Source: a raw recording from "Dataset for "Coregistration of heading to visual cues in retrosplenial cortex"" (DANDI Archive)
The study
The authors image calcium activity in the posterior dysgranular retrosplenial cortex of awake head-fixed mice in a round, air-floated chamber with visual cues on its wall, in local excitatory neurons or incoming axons. The collection was made to study how this cortex relates the sense of heading to visual landmarks.

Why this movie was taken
It is one of many such recordings, not chosen for its content. Male mouse SKKS095 (Slc17a7-Cre); a GCaMP6s virus was injected in the anterodorsal thalamic nucleus, and its axons are imaged in cortex by two-photon microscopy (stray labelled cell bodies or dendrites may show). Brightening reports calcium rises. A motor turns the chamber around the mouse; the wall pattern repeats every 180 degrees. This is the first rotation block, lit according to the protocol. Left: fluorescence, fixed contrast. Right: dF/F against each pixel's 25th percentile in the clip, -22.6% (black) to +242.8% (white). 150 frames, 0.4 s apart (4 raw frames averaged), 0 to 59.6 s; 1.82 µm per pixel. Heading starts at 218 degrees; full turns end at 18.6, 36.8 and 55.0 s. Sideways motion was corrected; focus shifts and bleaching were not. Cue positions were not recorded.

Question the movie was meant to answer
Does axon activity change as the chamber turns, where and when, and does any change relate to heading or to the repeating wall pattern?

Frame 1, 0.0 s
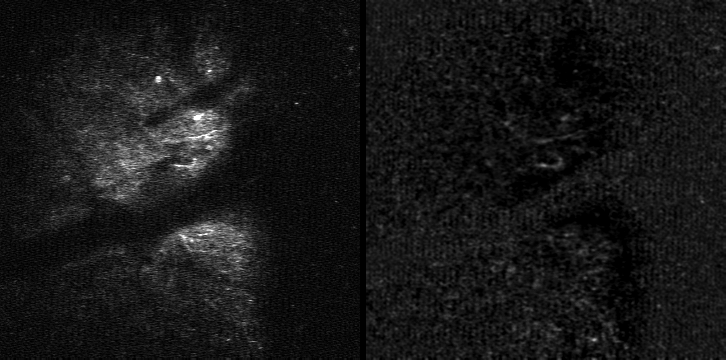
Axons from the anterodorsal thalamus carry the head-direction signal into retrosplenial cortex, and here GCaMP6s fills their branches and boutons. In other work, about half of recorded mouse anterodorsal units were classed as head-direction cells, most with a single preferred heading (PMC10932540), and anterior thalamic axons arborise largely in superficial retrosplenial cortex (PMC8233040, granular part), where their glutamate release can meet visual input on local dendrites. The fluorescent neuropil is split into two main patches by dark bands, probably surface blood vessels that shade the axons beneath.

The mouse's head is fixed while the chamber turns, so its vestibular organs should report no head rotation, and any update of the heading signal would have to come mostly from vision. A fibre locked to relative heading should brighten once per turn, about every 18 s. One following the repeating wall pattern should brighten twice, about every 9 s. GCaMP6s outlasts spiking by a second or more, so peaks will lag the heading that evoked them.

At the start most of the arbor is near baseline. A hooked fibre and thin, nearly parallel strands in the upper patch stand modestly above their own baseline in dF/F, as do a few specks in the lower patch. These segments are probably active or still clearing calcium from earlier spikes; one frame cannot tell which, or show tuning.

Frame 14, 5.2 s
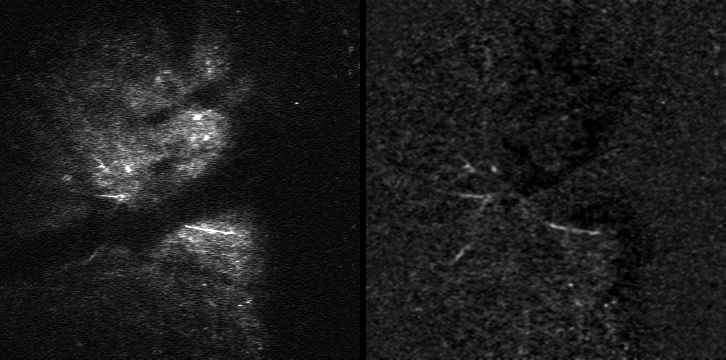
Separate groups of fibres have brief calcium rises in sequence, while most of the arbor stays near baseline. The hooked fibre dims over the first 2 s, so it was probably clearing calcium from earlier spikes. At 2.0 s a branched arbor in the upper patch brightens along its length, together with several long strands in the lower patch. The upper arbor halves in just over 1 s and is almost gone by 4.4 s, a pace GCaMP6s clearance explains. The surrounding landmarks hold still, so this looks like a real burst, probably spikes invading the branches of one or a few axons, though a stray labelled dendrite is possible.

At 5.2 s, different segments are bright along the lower margin of the upper patch, beside the dark band, and at the top of the lower patch. This could be another axon, or several, firing as heading advances by about 20 degrees per second. A bright spot in the upper patch has dimmed, so a small focus shift may also contribute. Tuning needs repeats on later turns.

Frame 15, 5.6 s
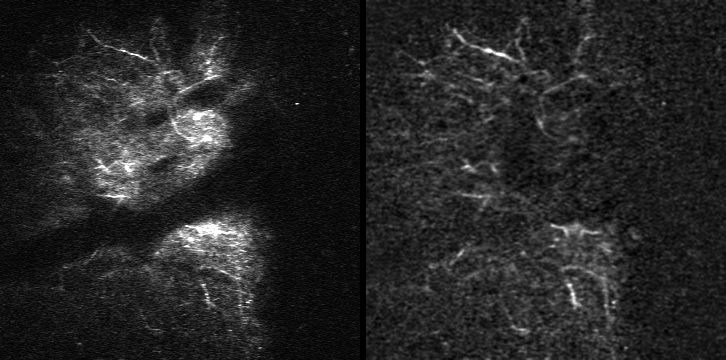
Many separate fibres in both patches brighten together within 0.4 s, unlike the smaller events before. A long strand crosses the top of the upper patch, thinner branches appear around it, a curved fibre bends along a vessel edge, and several strands light up in the lower patch. GCaMP6s can rise this fast after a burst, so this is probably a shared volley, perhaps from arousal, from several axons preferring this heading, or from spikes invading the branches of a few cells.

A shift in depth is a weaker explanation. Patch interiors and outer margins brighten together, whereas tissue sliding beneath shading vessels should darken some areas as it brightens others, and the resting texture between fibres changes no more than between the preceding quiet frames. The strand atop the lower patch and the star-shaped segment, both bright at 5.2 s, are still bright along the same paths, so that plane is still in view; the strand is now more continuous, with side branches beside it. This single event, under a third of the way through the first turn, cannot show heading tuning.

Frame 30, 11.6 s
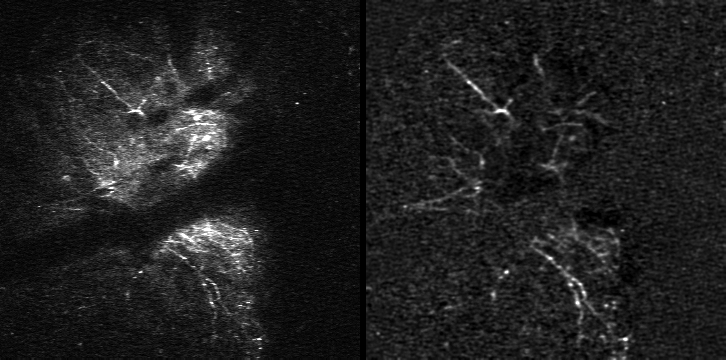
Labelled fibres fire in overlapping sets, and several of them fire more than once. The long top strand and the curved fibre beside the vessel peak between 6.0 and 7.2 s, sag by 8.0 s, rise again at 8.8 s and then decline, the strand halving in about 1 s as GCaMP6s clears. At 9.2 s left-hand branches and a forked diagonal fibre join them. By 10.0 s a straight fibre beside the dark band, oblique branches atop the lower patch and a beaded, curved fibre along its edge are bright too. The diagonal fibre falls to under half by 10.8 s and peaks again at 11.6 s, as clearance followed by renewed spiking would do, so no change of depth is needed, although a small one cannot be excluded.

In the lower patch, a vertical strand is bright from 6.4 to 7.6 s and then fades while upper fibres persist; paired beaded axons peak at 11.2 s. The top strand's two rises are about 55 degrees apart, so it is either broadly tuned or driven by something other than heading. The half turn at about 9.3 s falls inside this activity, so heading and wall pattern cannot be separated yet.

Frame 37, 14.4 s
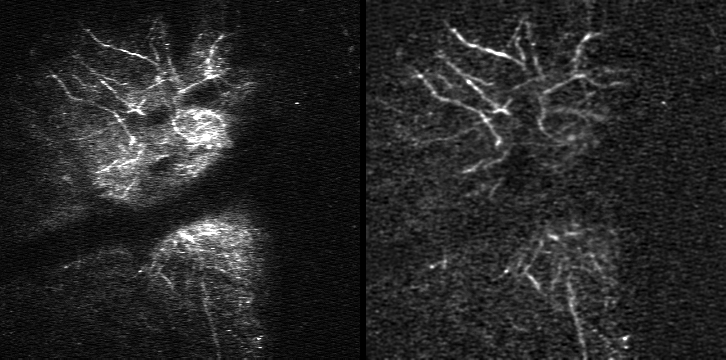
The labelled fibres go quiet, then many fire together. From 11.6 to 13.6 s the forked diagonal fibre, the left-hand branches and the paired beaded axons fade gradually, as GCaMP6s does when spiking stops. By 14.0 s branches across the upper patch and a long straight fibre in the lower patch brighten, and the upper branches are stronger at 14.4 s. At 14.0 s the vessel shadows and resting texture still match 13.6 s, so a real shared calcium rise is likely.

Arousal, shared heading input or axons with similar tuning could drive it. The smooth branches converging inward might also be a stray dendritic tuft, invaded by one dendritic calcium event.

The upper branches follow the same paths as at 8.8 to 9.2 s, so one set of processes is firing again; for the top strand and the vessel-side fibre it is the third rise, after about 6 and 8.8 s. The latest gap is about 5.2 s, or 100 degrees of rotation, which fits neither a full turn nor the 180-degree wall repeat.

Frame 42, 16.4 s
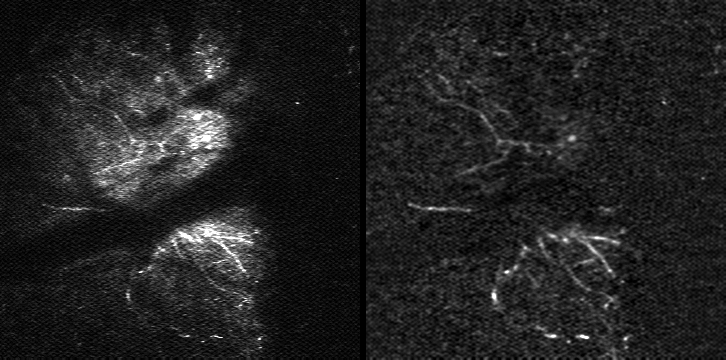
Activity passes from the upper branches to fibres around the lower patch, in the same order as about 5.5 s earlier. The upper branches fade over about 2 s, at a pace GCaMP6s decay can produce. From 14.8 s a thin branch links the remaining fork to a bright spot in the rounded patch. Outer twigs giving way to inner branches that meet at one spot would suit a stray apical tuft, with the spot perhaps its trunk, though an axon arbor remains possible.

By 15.2 s a beaded, curved fibre edging the lower patch, oblique branches at its top and a straight fibre beside the dark band are all bright, and they peak near 15.6 s. Beads suggest axonal boutons. All three were bright along the same paths at 10.0 s, also about 1 s after the upper branches. A repeated order favours firing in sequence over a chance shift in depth, although a plane drifting the same way twice could mimic it. The gap between the two rises, about 5.6 s or 110 degrees, fits neither a full turn nor the wall repeat.

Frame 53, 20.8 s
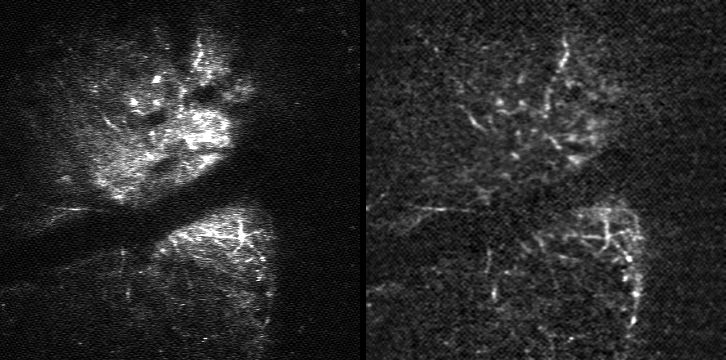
The axons fall nearly silent, one branched process then fires almost alone, and a broad volley follows that soon mixes with a depth change. From 16.4 to 18.0 s the fork and the fibres around the lower patch fade toward baseline, at a pace GCaMP6s clearance can explain. At 18.4 s a diagonal fibre ending in a small fork lights up in the upper patch, with a fainter fibre nearby, and is still bright at 19.2 s. It is the diagonal fibre that peaked at 11.6 and 14.4 s. Vessel shadows hold steady, so this is probably real spiking.

By 20.0 s oblique branches across the lower patch, its beaded edge and the straight fibre beside the dark band are bright, their third shared rise after 10.0 and 15.6 s. The gaps, roughly 110 and 85 degrees, fit neither a full turn nor the wall repeat, so arousal- or movement-linked firing is possible. A beaded strand near the top of the upper patch has joined by 20.4 s. By 20.8 s neuropil has spread past the lower patch's outer margin, with a beaded row along it, which points to a shifted plane. The first turn ended at 18.6 s, and no fibre has yet repeated at a matching heading.

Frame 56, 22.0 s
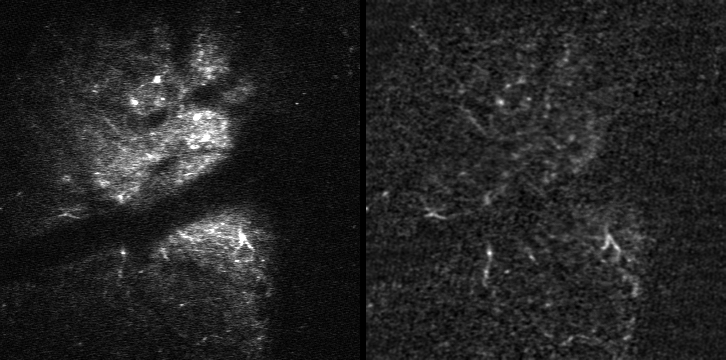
The volley subsides as the tissue eases back from a brief displacement, so calcium clearance and loss of fibres from the plane are mixed. The beaded row along the lower patch's outer margin is strong at 21.2 s, just when neuropil along the margins of both patches is brightest, and all of it falls by 22.0 s. Axons resting beneath the vessel's edge and carried into view would do this, with GCaMP6s decay contributing. The cross-shaped process loses its side arms but keeps a bright inverted Y, and the straight fibre beside the dark band gives way to a short branched segment. One cell clearing calcium should dim more evenly, so a plane sliding through branches at different depths fits better, although crossing axons could also make the cross. A compact spot at the upper patch's lower margin, at baseline until about 19 s, stays bright, so the plane has probably not fully returned.

This heading last came near 3.4 s, when a different branched arbor was fading. The paired beaded axons of 11.2 s, half a turn before the volley's peak, are not among the fibres in it, so they give no wall repeat.

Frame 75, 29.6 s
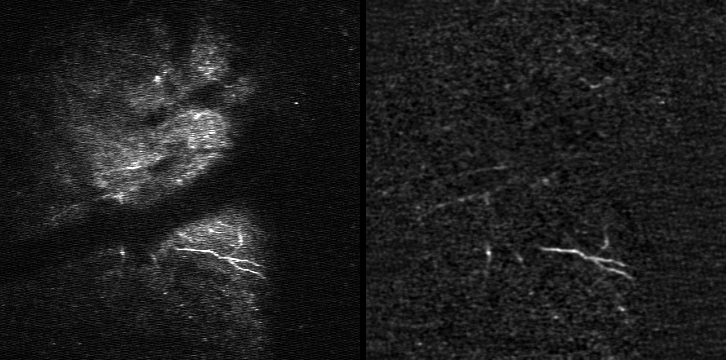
Different sets of fibres take turns carrying calcium over about 150 degrees of rotation. By 22.8 s the cross-shaped process has regained its arms, and the straight fibre beside the dark band and the beaded edge of the lower patch rise with it; by 24.4 s they are much dimmer. For the straight and beaded fibres this is a fourth rise, after 10.0, 15.6 and 20.0 s, at headings spread over about 260 degrees, so neither one preferred heading nor the wall repeat explains them. They move so closely together that they may be branches of one axon or share one drive.

A broader volley starts at 25.6 s and peaks near 26.4 s: two long, nearly parallel strands at the upper patch's lower margin, thinner branches above, and the top strand last active at 14.4 s. The margins brighten slightly at 26.4 s, so some displacement contributes, but the parallel strands dim over about 2 s, as calcium clearance would allow. A curved lower-patch segment lights by 27.2 s and a forked fibre beside it is brilliant by 28.4 s. The top strand's rise comes one turn after it was active near 7.6 s, but it also fired at 8.8 and 14.4 s, so tuning remains unproven.

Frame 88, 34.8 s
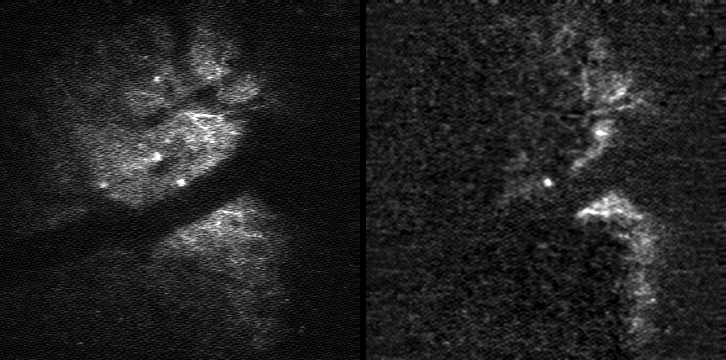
The axons finish one episode of firing and begin another, before a movement of the brain overtakes the recording. The forked fibre fades between 29.6 and 32.0 s, at a pace calcium clearance can explain. Its middle drops out at 30.4 s but returns, fainter, by 31.2 s, so that gap was probably a brief focus shift.

By 33.2 s, a short upright fibre, the strand atop the rounded patch, several compact spots and the curved lower-patch segment are bright together, and they weaken by 34.0 s. This resembles a brief shared burst. It comes about one turn after the 14.4 s volley, but the upright fibre and the strand were at baseline then, so it is not a heading repeat of that event. The curved segment was also bright near 20, 23 and 27.6 s, gaps too short for a full turn.

At 34.8 s the brightening is probably not firing. It hugs the outer margins of both patches and the lower patch's edge along the dark band, where resting neuropil now extends into formerly dark territory, while patch interiors stay near baseline. Tissue has probably shifted relative to the shading vessels, perhaps as the mouse moved.

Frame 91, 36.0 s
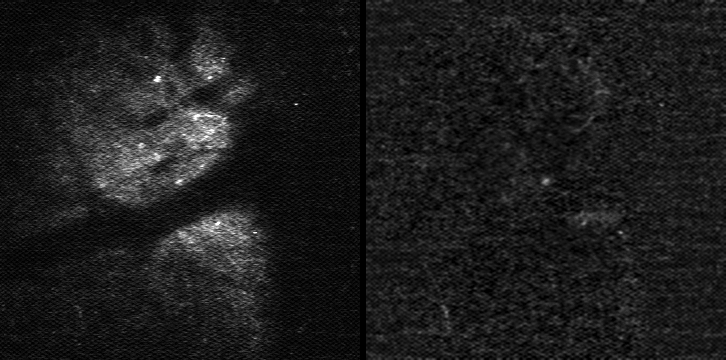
The axons are now nearly silent, and the broad brightening at 34.8 s has reversed as a movement artefact would. The outer margins of both patches and the lower patch's edge along the dark band stay bright at 35.2 s, then drop together to near baseline by 35.6 s, as the neuropil draws back from the territory it had entered. GCaMP6s clearance rarely removes so much signal in 0.4 s, so tissue has probably returned beneath the shading vessels. This supports the displacement reading.

A compact spot at the upper patch's lower margin flared with the jump and dims through 36.0 s. It is about 10 µm across, too large for a single bouton, so it may be a small stray cell body or a process seen end-on. It was already above its starting level from about 20 s, so a slow change of plane probably adds to its brightness. A few weak points atop the lower patch and a faint, thin branch in the upper patch are the only other signs of activity.

One turn earlier, near 17.8 s, the axons were also quiet, whereas parallel strands were bright half a turn ago. Silence is too common here to count as tuning.

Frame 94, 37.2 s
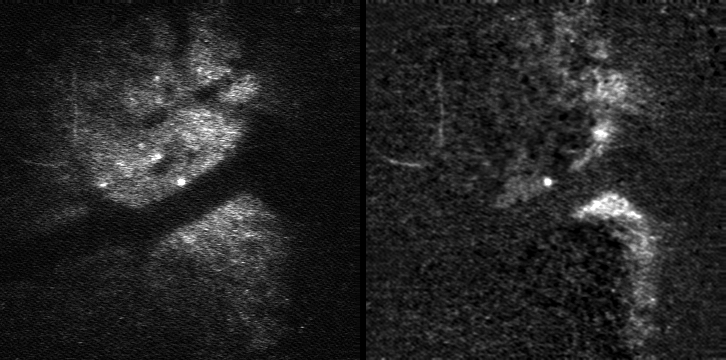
The quiet axons are overtaken by a second tissue displacement, although two thin fibres had probably begun firing just before it. Beside the upper patch, away from the dense neuropil, a straight fibre and a short curved one emerge faintly at 36.4 s and strengthen by 36.8 s, while the vessel shadows barely change. A small focus drift could also reveal them, and they are too weak to establish tuning.

At 37.2 s, neuropil again spreads over the outer margins of both patches and the lower patch's edge, much as at 34.8 s, and texture changes inside the upper patch. The two fibres stay in place, so the movement is probably largely in depth, shifting what the vessels shade. The compact spot at the upper patch's lower margin flares with this jump too, so focus sets much of its brightness.

The second turn ended at 36.8 s, but movement obscures any comparison with 18.6 s.

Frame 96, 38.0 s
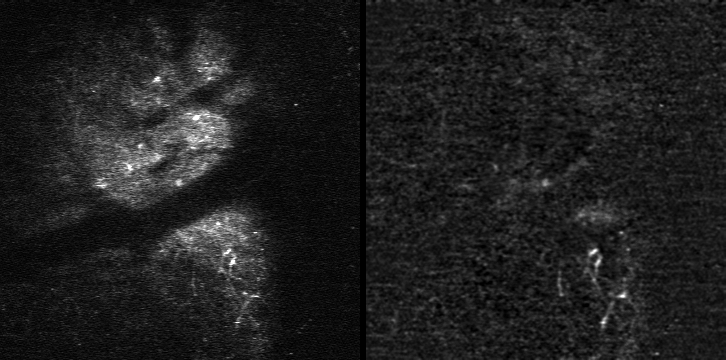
Axons in the lower patch probably begin a new calcium rise as the displaced tissue settles back. At 37.6 s the neuropil still covers the patches' outer margins, less strongly. Yet a short upright fibre and a faint loop have already emerged inside the lower patch. By 38.0 s the margins have collapsed to near baseline, and the upright fibre persists while the loop and a branched, beaded strand below it are bright. Because the first segments span the change of plane, firing is likely, although the returning focus may have revealed the rest.

The two thin fibres beside the upper patch fade at 37.6 s, before the tissue has returned, so calcium clearance may contribute. The compact spot dims sharply with the return, again favouring focus over firing.

Lower-patch branches were also bright near 20.0 s, about one turn earlier, but they follow other paths: the loop and beaded strand were at baseline then, and again near 1 to 2 s, two turns back. These fibres therefore show no heading repeat.

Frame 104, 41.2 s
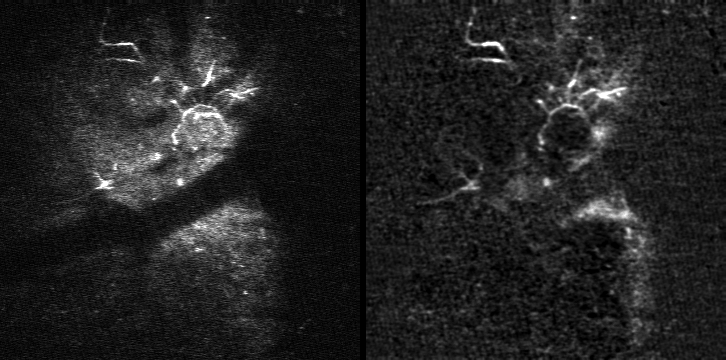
Calcium rises together in several separate upper-patch processes, after the lower-patch fibres have gone quiet. The loop and beaded strand stay bright at 38.4 s and have mostly faded by 39.2 s, as GCaMP6s clearance would allow, though a third tissue displacement is starting and peaks at 39.6 s. From 40.4 s, and strongly by 40.8 s, a hooked fibre and its parallel neighbour, an arched arbor over the rounded patch, a star-shaped process at the lower-left margin and thin lower-patch strands are bright. The margins are then near baseline, so this is probably real firing, whether from similar tuning or arousal.

At 41.2 s tissue shifts again. Outer branches flare and the lower strands vanish within 0.4 s, faster than clearance allows, but the arch, hooked pair and star stay lit. The displacement therefore changes which branches show without having made the rise. Such radiating branches also suit a stray dendritic tuft.

The star and one lower strand follow paths that were bright at 11.2 s, about 1.6 turns earlier, which fits neither a full turn nor the wall repeat. The arch and hooked pair were dark one turn earlier, near 22.6 s. Repeated displacements suggest a moving mouse, making arousal a serious rival.

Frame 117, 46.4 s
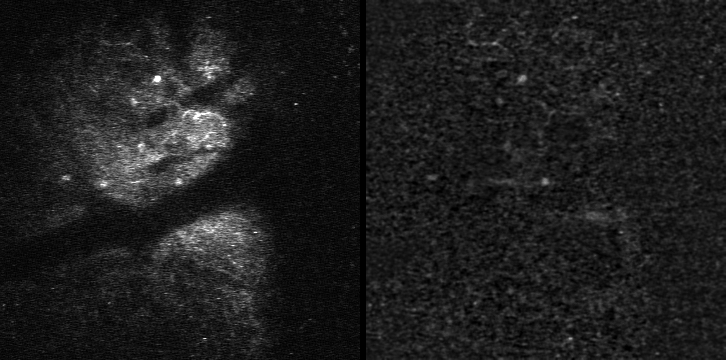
Calcium clears from the upper-patch processes after their shared rise, and one lower-patch fibre fires probably on its own. The arch over the rounded patch and the hooked pair stay bright through 42.8 s, then fade together, until by 46.4 s only faint traces remain. They take over 2 s to halve, against about 1 s for most earlier fibres, so spiking may have continued for a while before GCaMP6s cleared. Displacement cannot explain the fade, because the patch margins brighten at 42.8 and 45.6 s and recede at 44.0 and 46.4 s while the arch declines. The outer branches and the compact spot, however, still flare with the displacement.

From 43.2 s, peaking at 43.6 s, a long, nearly vertical fibre brightens in the lower patch; it is mostly gone by 45.6 s. It lies along the path of the vertical strand active at 6.4 to 7.6 s, two turns earlier, and the two peaks fall within about 10 to 15 degrees of one heading. This is the best-matched heading repeat so far. Yet the fibre stayed at baseline near 25 s, one turn between them, so either the plane missed it or the match is chance.

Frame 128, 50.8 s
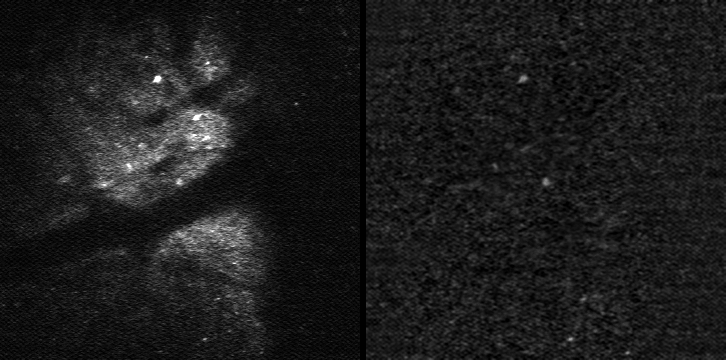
Several separate upper-patch processes fire together once the moving tissue settles. Displacement is brief: the outer margins brighten slightly at 47.2 s and more at 48.0 s, then recede by 48.8 s, when an arched fibre in the rounded patch is just visible. By 49.2 s the arch, a curved fibre at the patch's lower-left margin, an oblique strand beyond it and fine branches above are bright, while the vessel shadows barely change. This is probably a real calcium rise. All are dimmer by 50.0 s and nearly gone by 50.8 s, as GCaMP6s clears after a short burst.

The rise comes 8.4 s, about 165 degrees, after the 40.8 s event, near the wall repeat, but the fibres differ: the earlier arch stays dark now. This arch and the curved fibre instead resemble segments bright at 20.0 s, about 1.6 turns earlier, which fits neither a full turn nor the wall repeat. Each of the last two events followed a displacement peak by 1.2 s, so movement-linked arousal remains possible.

The compact spot stays bright with the margins settled, so these displacements alone do not set its brightness; a slower change of plane may add to it.

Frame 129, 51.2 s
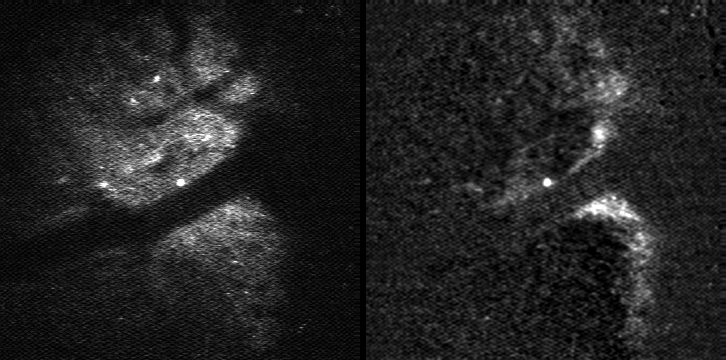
The brain tissue moves again, so this sudden brightening is probably not an axonal volley. Within 0.4 s, resting neuropil spreads into the dark band and past the outer margins of both patches, while much of the lower patch's interior falls below its own baseline. Calcium clearance could not darken nearly silent axons that far so fast; tissue sliding in depth beneath shading vessels could. One bright point in the upper patch also dims as another emerges nearby, as expected if the plane now cuts different axon segments.

The compact spot at the upper patch's lower margin stays in place but flares strongly, so focus sets much of its brightness, even though it was visible before the jump. A faint oblique fibre in the upper patch is too weak to call firing.

Displacements since 34.8 s recur irregularly, about 1 to 3 s apart, matching neither the 18 s turn nor the 9 s wall repeat. Bouts of mouse movement are a likelier cause, and they obscure heading comparisons here.

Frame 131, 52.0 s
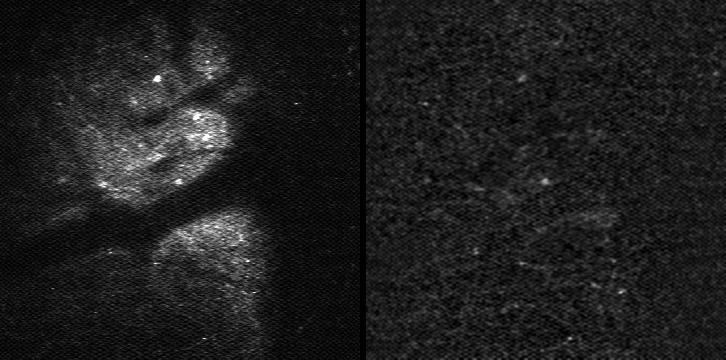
The displaced tissue settles back, and the axons beneath are nearly silent. At 51.6 s neuropil still spreads past the patches' outer margins, slightly more weakly. By 52.0 s it has drawn back, and the darkened lower-patch interior has returned to its own baseline. Loss and recovery together within 0.4 s fit tissue moving back beneath the shading vessels, not calcium clearance. The faint oblique fibre extends into a thin arch at 51.6 s, then largely disappears with the return, so the shifted plane probably revealed it. The compact spot falls to a weak remnant, again mainly through focus, and only scattered points remain in the lower patch.

This quiet bears on tuning. The heading of the burst at 33.2 s came round again at about 51 s, yet its upright fibre and strand are at baseline. The top strand of the 14.4 s volley is dark too, as it was at 33 s. Displacement could have hidden a brief burst, but a strong one should have left lingering GCaMP6s signal at 52.0 s. Neither event therefore repeats with heading in these frames.

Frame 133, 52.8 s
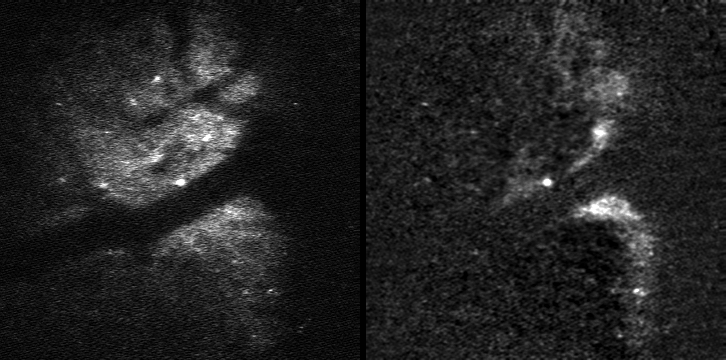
The brain tissue is displaced again only 0.8 s after settling, and the axons show no convincing firing of their own. At 52.4 s neuropil just begins to brighten at the lower patch's edge along the dark band. By 52.8 s it extends past the outer margins of both patches, and a small island beyond the upper patch brightens as the lower patch's interior falls below baseline. Axons firing would not darken their neighbours, so tissue moving in depth beneath the shading vessels fits better. Fine texture in the lower patch also blurs, and a bright point in the rounded patch fades as the plane changes.

The compact spot at the upper patch's lower margin strengthens slightly, then flares with the jump, again tracking focus. Paired points at the lower patch's outer side brighten too, probably boutons entering the plane, though firing is possible.

This follows the 51.2 s displacement by 1.6 s, in keeping with the irregular spacing of earlier ones. Irregular movement bouts are likelier than anything tied to rotation.

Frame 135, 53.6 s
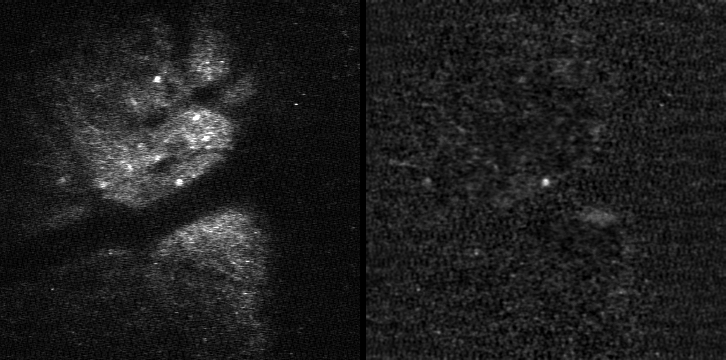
The displaced tissue settles back again, and the axons beneath are almost silent. The bright neuropil along the outer margins of both patches mostly collapses by 53.2 s, while the darkened interior of the lower patch recovers. A faint remnant along the dark band is still there at 53.6 s, so the return is probably incomplete. A bright point in the rounded patch that faded at 52.8 s is visible again, as expected if the plane has come back to its earlier depth. The paired points at the lower patch's outer side lose most of their dF/F signal within 0.4 s, which favours boutons passing through focus over firing. The compact spot dims but outlasts the margins, so some raised calcium there remains possible.

A thin straight strand and a short curved one beside the upper patch, away from dense neuropil, appear faintly at 53.2 s and persist at 53.6 s. They follow the paths of the pair that rose from 36.4 s and peaked at 37.2 s, about 45 degrees short of a full turn earlier. Both appearances accompany a displacement, but the strands stayed dark during the jumps at 34.8 and 51.2 s, so weak firing may contribute as well as focus.

